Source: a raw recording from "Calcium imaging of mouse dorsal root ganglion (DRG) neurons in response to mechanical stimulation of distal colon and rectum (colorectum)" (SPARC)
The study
Colorectum, spinal nerves and T12 to S1 DRGs were removed together and kept in 32–34°C Krebs solution. The authors stimulated the attached colorectum mechanically (distension, mucosal shear) and then chemically, to characterize its sensory neurons and map them across ganglia.

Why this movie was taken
It is one of many routine recordings across mice, ganglia and stimuli, not chosen for what it shows. L5 DRG, female, 19.5 weeks, zymosan group. The file name indicates mucosal shear (fluid flow along the lining; 20–30 ml/min in the protocol); onset times are not recorded. VGLUT2 neurons express GCaMP6f (brighter when calcium rises); widefield. Only a small share of a ganglion's neurons serve the colon. Top: fluorescence, reduced in size. Bottom: same field, aligned, each spot's rise over baseline relative to its surroundings (black none, white 4%), lightly smoothed; it hides field-wide changes, and movement, focus shifts or debris can light it up. Rings or crescents are probably dust. 175 frames, listed as 0–34.8 s, one in 12 of 2100, so brief events may be missed. Scale is not recorded; the record's frame rate does not fit this file.

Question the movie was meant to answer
Do any neurons in this ganglion change calcium during colorectal mucosal shear, and if so, which and when?

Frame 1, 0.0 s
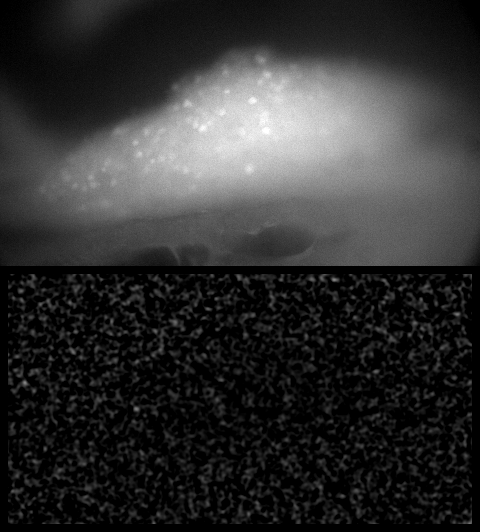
The L5 dorsal root ganglion holds the cell bodies of sensory neurons, each sending one axon branch to peripheral tissue and another toward the spinal cord. In the colorectum, flow along the lining can deform nerve endings and open mechanically gated channels. Spikes travelling up the axon can invade the soma and open voltage-gated calcium channels, so GCaMP6f in VGLUT2 neurons reports firing indirectly, as a quick rise and slower decay. Most L5 neurons are known to serve skin and muscle of the hindlimb, so mucosal shear should recruit few cells, possibly none. Zymosan is commonly used to inflame and sensitize colonic afferents, but one recording cannot show that effect.

At the start the ganglion looks largely quiet. Dozens of small round somata stand out, mostly along one flank and toward the tapered end, over the diffuse glow of deeper, out-of-focus cells. Their steady brightness reflects indicator content and depth as well as resting calcium, so a bright soma is not necessarily firing. The relative-rise map is mostly noise; one faint compact spot appears to lie over a soma in the flank cluster, perhaps a small calcium rise, but a single frame cannot separate that from noise. Whether shear has begun is unknown.

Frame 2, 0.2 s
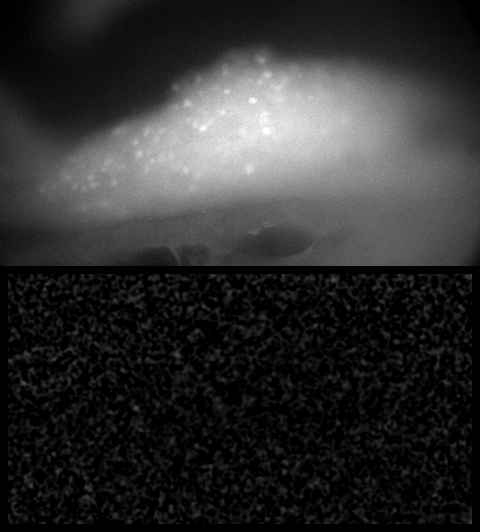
No new neuron is recruited in this interval, and the ganglion still looks quiet. The one hint of activity is the small soma in the flank cluster flagged at the start. Its compact spot on the relative-rise map reappears in the same place, dimmer, while most of the surrounding speckle rearranges. Recurrence over the same cell body makes random noise alone less likely and fits slightly raised calcium, perhaps the tail of firing from before the recording began, as pumps and buffers clear calcium over hundreds of milliseconds or longer. The rise is only a small fraction of the map's 4% range, though, and the background speckle dims too, so two frames cannot establish a decay. A slight shift of this bright soma against its surroundings could also leave such a mark.

The other somata keep their steady brightness, so there is no sign yet of a shear-evoked response.

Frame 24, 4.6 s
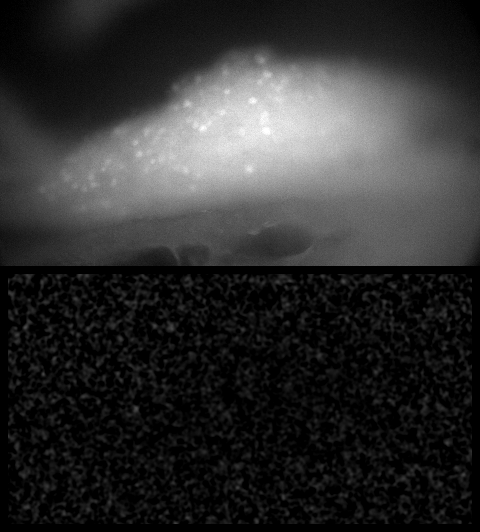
The ganglion stays largely quiet for these 4.4 s: no new soma rises clearly out of the noise, so there is still no recognizable shear response. The exception to watch is the same small soma in the flank cluster. Its signal falls from about 1% at 0.2 s to 0.4% by 1.4 s, recovers to nearly 1% at 2.8 s, dips, and is back at 1% over the same cell body at 4.6 s. This weakens my earlier idea of one decaying tail from firing before the recording.

If the signal is real, an occasional spike or short burst, each admitting a little calcium that is then cleared, would fit better. Such firing could be spontaneous or could come from the colon. The peaks reach only about twice the surrounding speckle and a quarter of the map's 4% limit, so they are weak. Movement is not an easy explanation, because the soma does not measurably shift. A larger, sustained rise would be more convincing.

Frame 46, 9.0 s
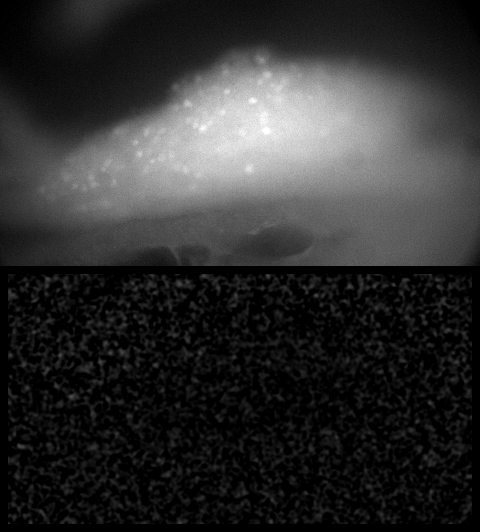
No further neuron shows a convincing calcium rise over these 4.4 s, so there is still no recognizable population response to shear. The small soma in the flank cluster keeps fluctuating: its signal reaches about 1.2% between 5.0 and 5.6 s, sinks to near 0.6% at 6.2 s, returns to about 1% from 7.4 to 8.2 s and falls toward the speckle by 9.0 s.

The early peak is slightly larger than any since the first moment of the recording, and few other spots on the ganglion match its strength or its repeated return to one cell body, so chance is unlikely. Neither this soma nor its bright neighbours shift measurably, which makes tissue movement a poor explanation. Sparse spontaneous spiking is the likeliest cause, each rise being cleared before the next. But the signal does not build as sustained firing would make it, so I would not call the cell a responder to shear.

The faint patches at 9.0 s toward the tapered end lie partly beyond the ganglion, where dim tissue makes the relative measure noisier, so they are not evidence of recruited neurons. Either shear has not begun, or it is not driving strong firing in the neurons in focus.

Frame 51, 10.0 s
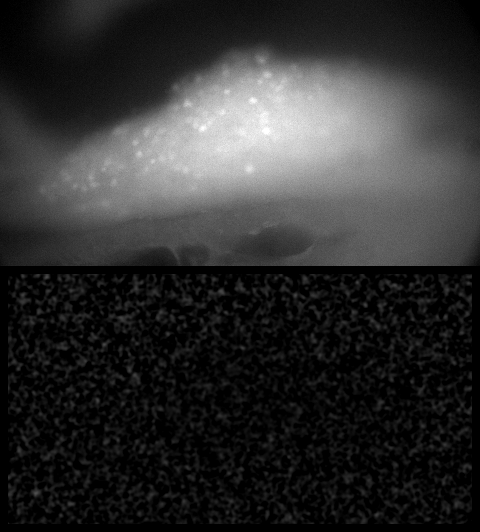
The ganglion stays quiet over this second, with no soma showing a calcium rise that stands out and persists. The patches near the tapered end at 9.0 s do not hold their positions, which supports reading them as noise. The small soma in the flank cluster shows no distinct spot at 10.0 s either, so its earlier flicker still has not grown into a response.

A burst strong enough to load a soma with calcium would be expected to leave GCaMP6f raised across several of these samples, because the signal usually decays over hundreds of milliseconds. Instead the faint marks rearrange between samples, including one at 10.0 s at or just beyond the flank's edge. Isolated spikes could still go undetected, as could firing in deeper neurons blurred into the glow. The silence therefore does not show whether shear has begun; it shows only that no visible soma is firing strongly enough to detect.

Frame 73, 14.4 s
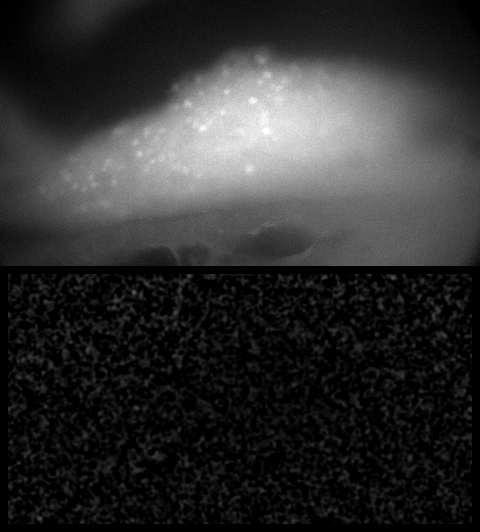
The ganglion stays mostly quiet through these 4.4 s, with no strong or sustained calcium rise in any visible soma. The small flank soma is silent from about 10.2 to 11.8 s, then returns weakly: faint compact marks of 0.7 to 0.85% reappear over it near 13.2 s and again from 13.8 to 14.4 s. That pattern still fits sparse spontaneous spiking better than a developing discharge, because each rise is small and none builds on the last.

At 14.2 to 14.4 s a faint patch also appears deeper in the tapered half, toward the margin opposite the flank. It is irregular and not clearly matched to a soma, so it is probably noise rather than a recruited neuron.

If shear is already under way, it is not driving a detectable sustained discharge in the neurons in focus. That would fit an L5 ganglion with few colonic neurons, but shear that has not yet begun would look the same. Brief, sparse spiking could also have decayed between samples.

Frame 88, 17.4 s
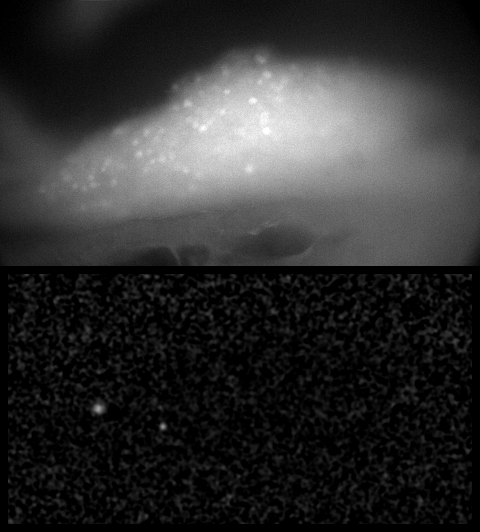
Two neurons in the tapered half of the ganglion now show the first convincing calcium rises, each as a compact, soma-sized spot well above the speckle. The stronger lies near the flank margin. It gives a weak, brief trace at 15.4 s, returns faintly from about 16.4 s, and climbs from about 0.9% at 16.8 s to 2.3% at 17.4 s. The second coincides with a visible soma deeper in the ganglion; it leaves baseline at about 17.0 s and reaches 1.9% by 17.4 s. Local movement is a poor explanation, because equally bright neighbouring somata stay unlit.

Rises within about half a second fit spike bursts opening voltage-gated calcium channels in both somata. The flank cell has no sharp outline and its spot is about one and a half times as wide, so it is probably slightly out of focus; diffuse glow also dilutes its measured change. Its weak foot suggests a few scattered spikes before the main burst.

Near-simultaneous recruitment of so few cells would fit shear reaching colorectal endings, but with onset unknown, coincident spontaneous firing remains possible. The 14.4 s patch does not return, supporting noise.

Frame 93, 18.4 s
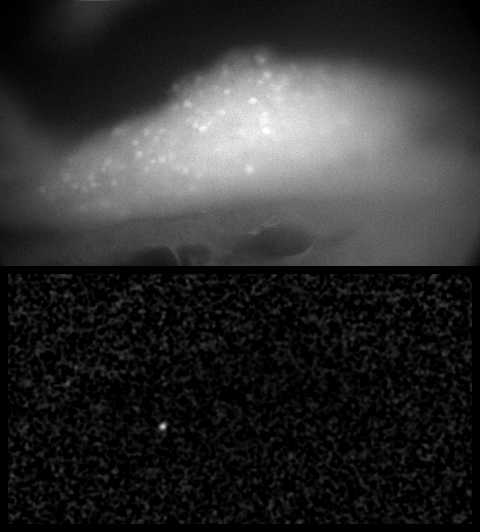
The two active neurons now part ways: calcium clears from the cell near the flank margin while it keeps building in the deeper one. The flank neuron holds its peak until about 17.6 s, then fades to a trace by 18.2 s and into the noise by 18.4 s, as expected if a short burst ends and pumps and buffers remove the calcium. The second soma brightens steadily to about 18.2 s and stays high at 18.4 s. GCaMP6f reports a single spike with a quicker rise, so this climb fits continued spiking, with entry first outpacing clearance and then roughly balancing it.

Opposite trends in cells so close together argue further against shared movement or a focus shift. The flank cell could be a rapidly adapting afferent and the other a more sustained one, but that is a guess: shear onset is unknown, and separate spontaneous bursts would look similar. No other soma has joined them.

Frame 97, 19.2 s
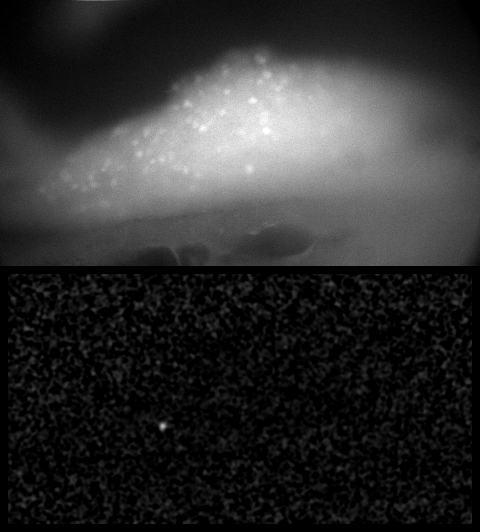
The deeper neuron holds its calcium high while the rest of the visible ganglion stays quiet. Its soma-sized spot remains in place at nearly the same strength from 18.4 to 19.2 s; the slight dimming by the end is too small to call recovery. This supports continued spiking, with calcium entry roughly matching removal. One earlier burst followed by slow clearance is less likely, since the signal should by now be falling steadily, though slow extrusion or saturated buffers in this cell could prolong it. These durations rest on listed times that may not be exact.

The flank neuron does not fire detectably again, so its response was a single brief event, and no other soma joins. Sustained firing in one cell would fit a slowly adapting afferent under continuing flow, but ongoing spontaneous discharge would look the same. A fall tied to the end of shear would help, but that time is not recorded.

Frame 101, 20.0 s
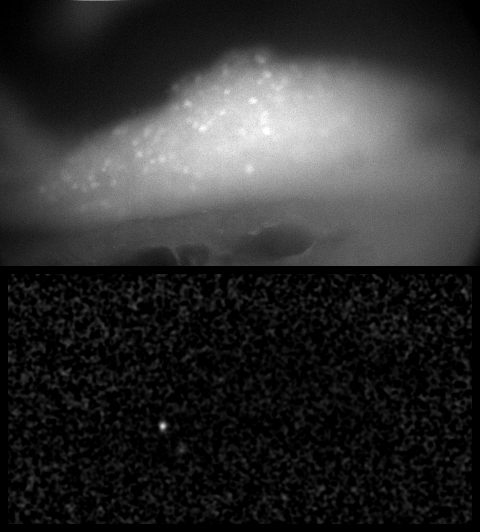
The deeper neuron is still firing, probably somewhat faster: its calcium climbs again instead of draining away. Its soma-sized spot brightens gradually from 19.2 to 20.0 s over the same cell body. A single earlier burst with slow clearance would not produce a renewed rise, so that alternative to continued spiking now looks unlikely. Fresh calcium entry is again outpacing removal, whether from more frequent spikes or another burst.

A second, much weaker rise may be starting close by, on the side away from the flank margin. A trace appears there at 19.4 s and stays in roughly the same place as a soft patch through 20.0 s, longer than the surrounding speckle does. It is broad and not clearly matched to a sharp soma, so it could be a neuron below focus that is beginning to fire. It remains too near the noise to count as recruited.

Growing activity would fit continuing shear, but spontaneous discharge remains possible.

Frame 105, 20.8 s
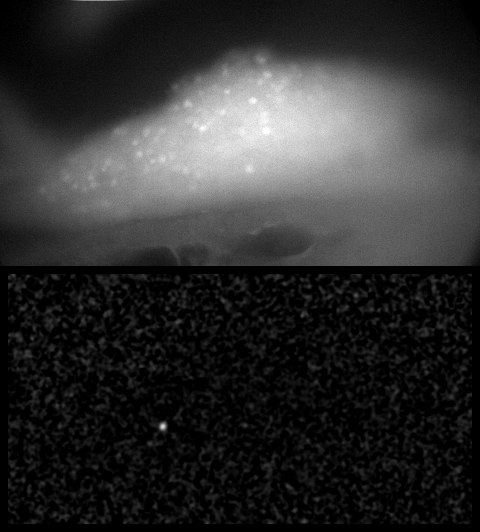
The deeper neuron now sits on a calcium plateau rather than continuing to climb: its soma-sized spot stays nearly as bright, over the same cell body, from 20.0 to 20.8 s. After the renewed rise, entry and removal appear to have come back into balance at a higher level, which fits spiking that continues at a fairly steady rate. The indicator sums closely spaced spikes, so the plateau does not give that rate.

The weak patch beside it does not develop into a lasting response. It is still present at 20.2 s, nearly lost at 20.4 s and indistinguishable from speckle by 20.6 s. Having held its place for nearly a second, it may have been a brief, small calcium rise in a neuron below focus, but it was never strong enough to count as a responder.

Activity is thus again confined to one visible soma. That would fit a slowly adapting colonic afferent under steady flow, though ongoing spontaneous firing is not excluded.

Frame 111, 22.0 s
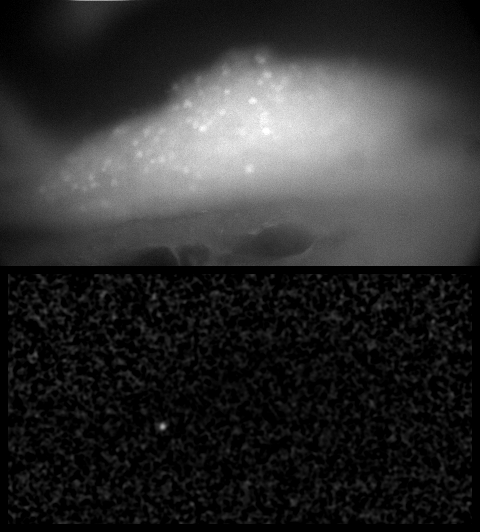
The deeper neuron's calcium is starting to come down: entry no longer quite keeps up with removal, so the plateau is giving way to a slow decline. Its soma-sized spot dims gradually from 20.8 to 22.0 s, staying over the same cell body and well above the speckle.

The decline is much gentler than in the flank neuron, which fell from its peak into the noise in under a second. Probably the deeper cell is still spiking at a lower rate, as a slowly adapting afferent would under continuing flow. But it may instead have stopped firing: a longer discharge loads the soma with more calcium, and mitochondria that took some up can release it slowly, stretching out the recovery. A steady fall to baseline would favour that reading, and a levelling off or new rise would favour continued firing.

No other soma joins, and the flank neuron stays silent. With shear timing unrecorded, the decline cannot be tied to flow ending.

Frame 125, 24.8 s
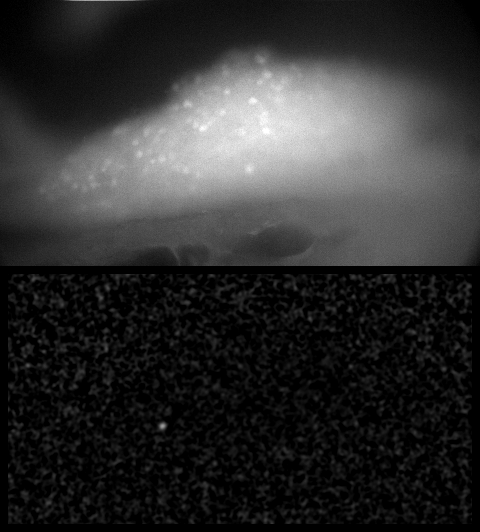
The deeper neuron's decline is interrupted by fresh calcium entry. Its signal bottoms near 2.2% at 22.2 to 22.4 s, climbs over about a second to 2.7% at 23.2 s, then eases to about 2.1% by 24.0 s and stays there through 24.8 s, always over the same cell body. By the test set in the last note, this new rise favours continued spiking over a discharge that had ended: slow mitochondrial release can hold calcium up after firing stops, but it would not readily make it climb again.

The neuron therefore seems to fire unevenly, with a brief quickening superimposed on a slowly falling rate, and calcium has now stayed high for more than seven seconds since onset. A slowly adapting afferent under flow that is not perfectly steady would look like this, and so would ongoing spontaneous discharge. The flank neuron stays silent and no other soma joins, so any drive from the colon is reaching very few of the neurons in focus.

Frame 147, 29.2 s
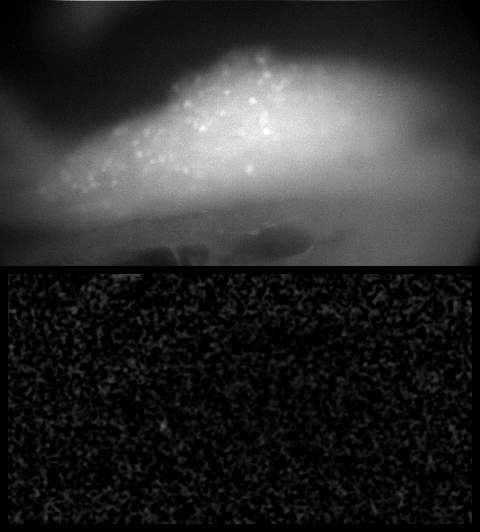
The deeper neuron's long discharge slackens: its calcium leaves the plateau and drains to about a quarter of its peak, then returns twice at a low level. The fall is gentle to 25.6 s and steeper from there to 0.8% at 27.0 to 27.2 s, just above the speckle. The signal recovers to about 1.2% at 28.2 s, dips at 28.6 to 28.8 s and is back at 1.2% by 29.2 s, over the same cell body.

The steep part, with a time constant near two seconds, fits spiking that slows sharply or stops while pumps remove calcium. It does not by itself prove the plateau was firing, because mitochondria that finish releasing stored calcium can also end a plateau this way. The two small returns fit renewed sparse spikes better than simple emptying, but they are weak, and slight movement of this soma could contribute.

The flank neuron stays silent and no other soma joins. The decline could mark adaptation, a weaker shear stimulus or a pause in spontaneous discharge; without stimulus times these cannot be separated.

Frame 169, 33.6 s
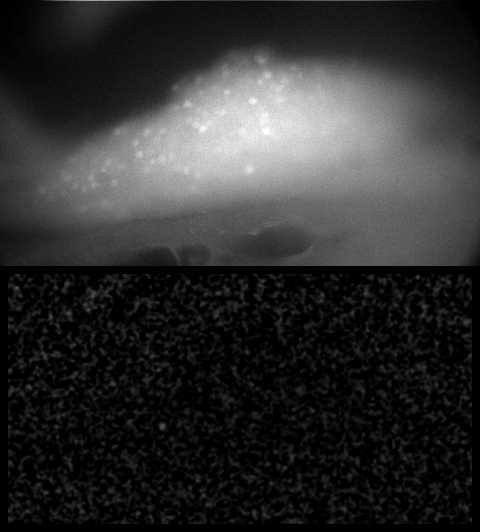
The deeper neuron fires again. Its calcium rises from about 1.2% at 29.2 s to 1.8% by 29.6 s and a second peak of 2.2% near 30.6 s, roughly 70% of the first. It stays near 2% through 32.2 s, drops to 1.4% by 32.6 s and then drains more slowly to about 1.1% at 33.6 s. The compact spot stays over the same soma, and the weak returns before 29.2 s now look like the start of this second episode, which makes slight movement a less likely cause of them.

Mitochondrial release might prolong a plateau, but it would not readily produce a fresh rise after calcium had fallen to a quarter of its peak; renewed spiking and calcium entry explain it better. The later fall fits spikes slowing or stopping while pumps catch up.

A second bout could reflect a varying colonic stimulus, such as uneven flow or a gut contraction. A neuron that bursts spontaneously would look the same. The flank neuron stays silent, and no other soma shows a lasting rise.

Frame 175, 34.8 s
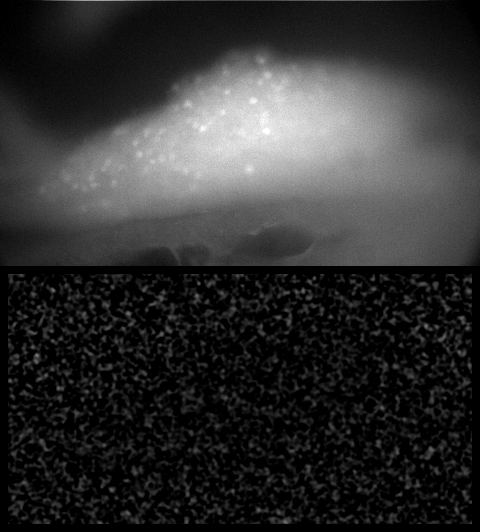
The deeper neuron is still clearing its second calcium load as the recording ends. Its spot weakens from 33.6 to 34.0 s and sinks into the speckle from about 34.4 s, as expected if spiking has stopped or become sparse while pumps catch up. Its fluorescence nevertheless stays about 1% above the level before the first rise, roughly a quarter of the first peak, so recovery is incomplete. A faint patch in mid-ganglion at about 34.6 s looks like slight tissue movement. The stronger speckle at 34.8 s extends beyond the ganglion, so it is noise, not recruitment.

Overall, two neurons showed convincing calcium rises: the flank cell in one brief burst that peaked near 17.6 s, and the deeper cell for about ten seconds from 17.0 s, then again around 30.6 s. A small flank soma fluctuated weakly earlier. Their nearly shared onset fits a common colonic drive reaching a transient and a more sustained afferent. That remains a guess: without shear times, spontaneous firing is not excluded, and no effect of zymosan can be inferred.

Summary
The L5 ganglion holds sensory neuron somata whose axons can carry spikes from the gut. Spikes reaching a soma open voltage-gated calcium channels. GCaMP6f reports the entry, and pumps and buffers then clear the calcium. No soma showed a strong rise for about the first 16.8 s, although one small flank soma fluctuated weakly, by about 1%, for the first 9 s and again near 14 s, without measurable movement. Two neurons in the tapered half then became active almost together. The cell near the flank margin showed a weak trace from about 16.4 s, peaked at 17.6 s and fell with a time constant of about 0.5 s, as expected for one short burst. The deeper cell left baseline at about 17.0 s, climbed to a peak near 20.6 s and stayed high to 24.8 s, with a fresh bump at 23.2 s, probably through continued, uneven spiking. It fell to about a quarter of its peak by 27.0 s, rose again to a second peak near 30.6 s, and had not fully recovered when the recording ended. The other visible somata showed no convincing, lasting rise. Listed times may not be exact.

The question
Yes, two neurons changed calcium during this recording: the flank-margin cell once, at about 17 to 18 s, and the deeper cell from 17.0 to about 27 s and again around 30.6 s. The movie answers the question only partly. The frames at 17.4, 19.2, 22.0 and 30.8 s show compact rises over single cell bodies while their neighbours stay unlit, whereas 10.0 s shows none. Shear times are not recorded, so the near-shared onset suggests a colonic drive but does not separate it from spontaneous firing. Other recordings of this ganglion help: the same deeper soma also lit up in a second shear recording, from about 26.4 s, and in one with probable distension, from about 15 s, each time after a quiet start, while the flank cell stayed silent in both. Quiet followed by a response in all three fits a colonic afferent better than continual spontaneous firing, without proving it. Sparse spikes and neurons below focus could have been missed.

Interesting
1. The two neurons started within about half a second but stayed active for very different times. The flank cell resembles mucosal afferents, which are generally silent at rest and give a brief burst to stroking [PMC6288476]; the deeper cell may be more slowly adapting. Yet in related recordings only 7 of 791 colorectal afferents lay in L5, and all seven were high-threshold muscular [PMC6513768]. The deeper cell may therefore sense wall stretch caused by the flow rather than shear itself. I am confident of the different time courses, but not of the classes. Repeated, time-stamped shear and distension steps with pressure recording would test this.

2. The deeper neuron fell to about a quarter of its peak, then rose again, and had a smaller bump at 23.2 s. In all three recordings its signal fell with a time constant of about 2 to 3 s, too fast to explain a plateau lasting over seven seconds without new calcium entry. Gut contractions, uneven flow or intrinsic bursting could cause the repeated rises. I am fairly sure of the second bout, but not of its cause. Recording colonic pressure and flow, relaxing gut muscle, and blocking nerve conduction between colon and ganglion would separate these.

3. A weak, broad patch lay beside the deeper neuron from about 19.2 to 20.4 s. It did not follow that cell's time course, so scattered light is unlikely; it may be a neuron below focus, or a neighbour influenced by the active cell. In other work, colonic inflammation increases gap-junction coupling between the satellite glia around different DRG neurons [PMC4602093]. My confidence is low. Confocal or two-photon imaging during repeated stimulation, with and without gap-junction block, would test it.

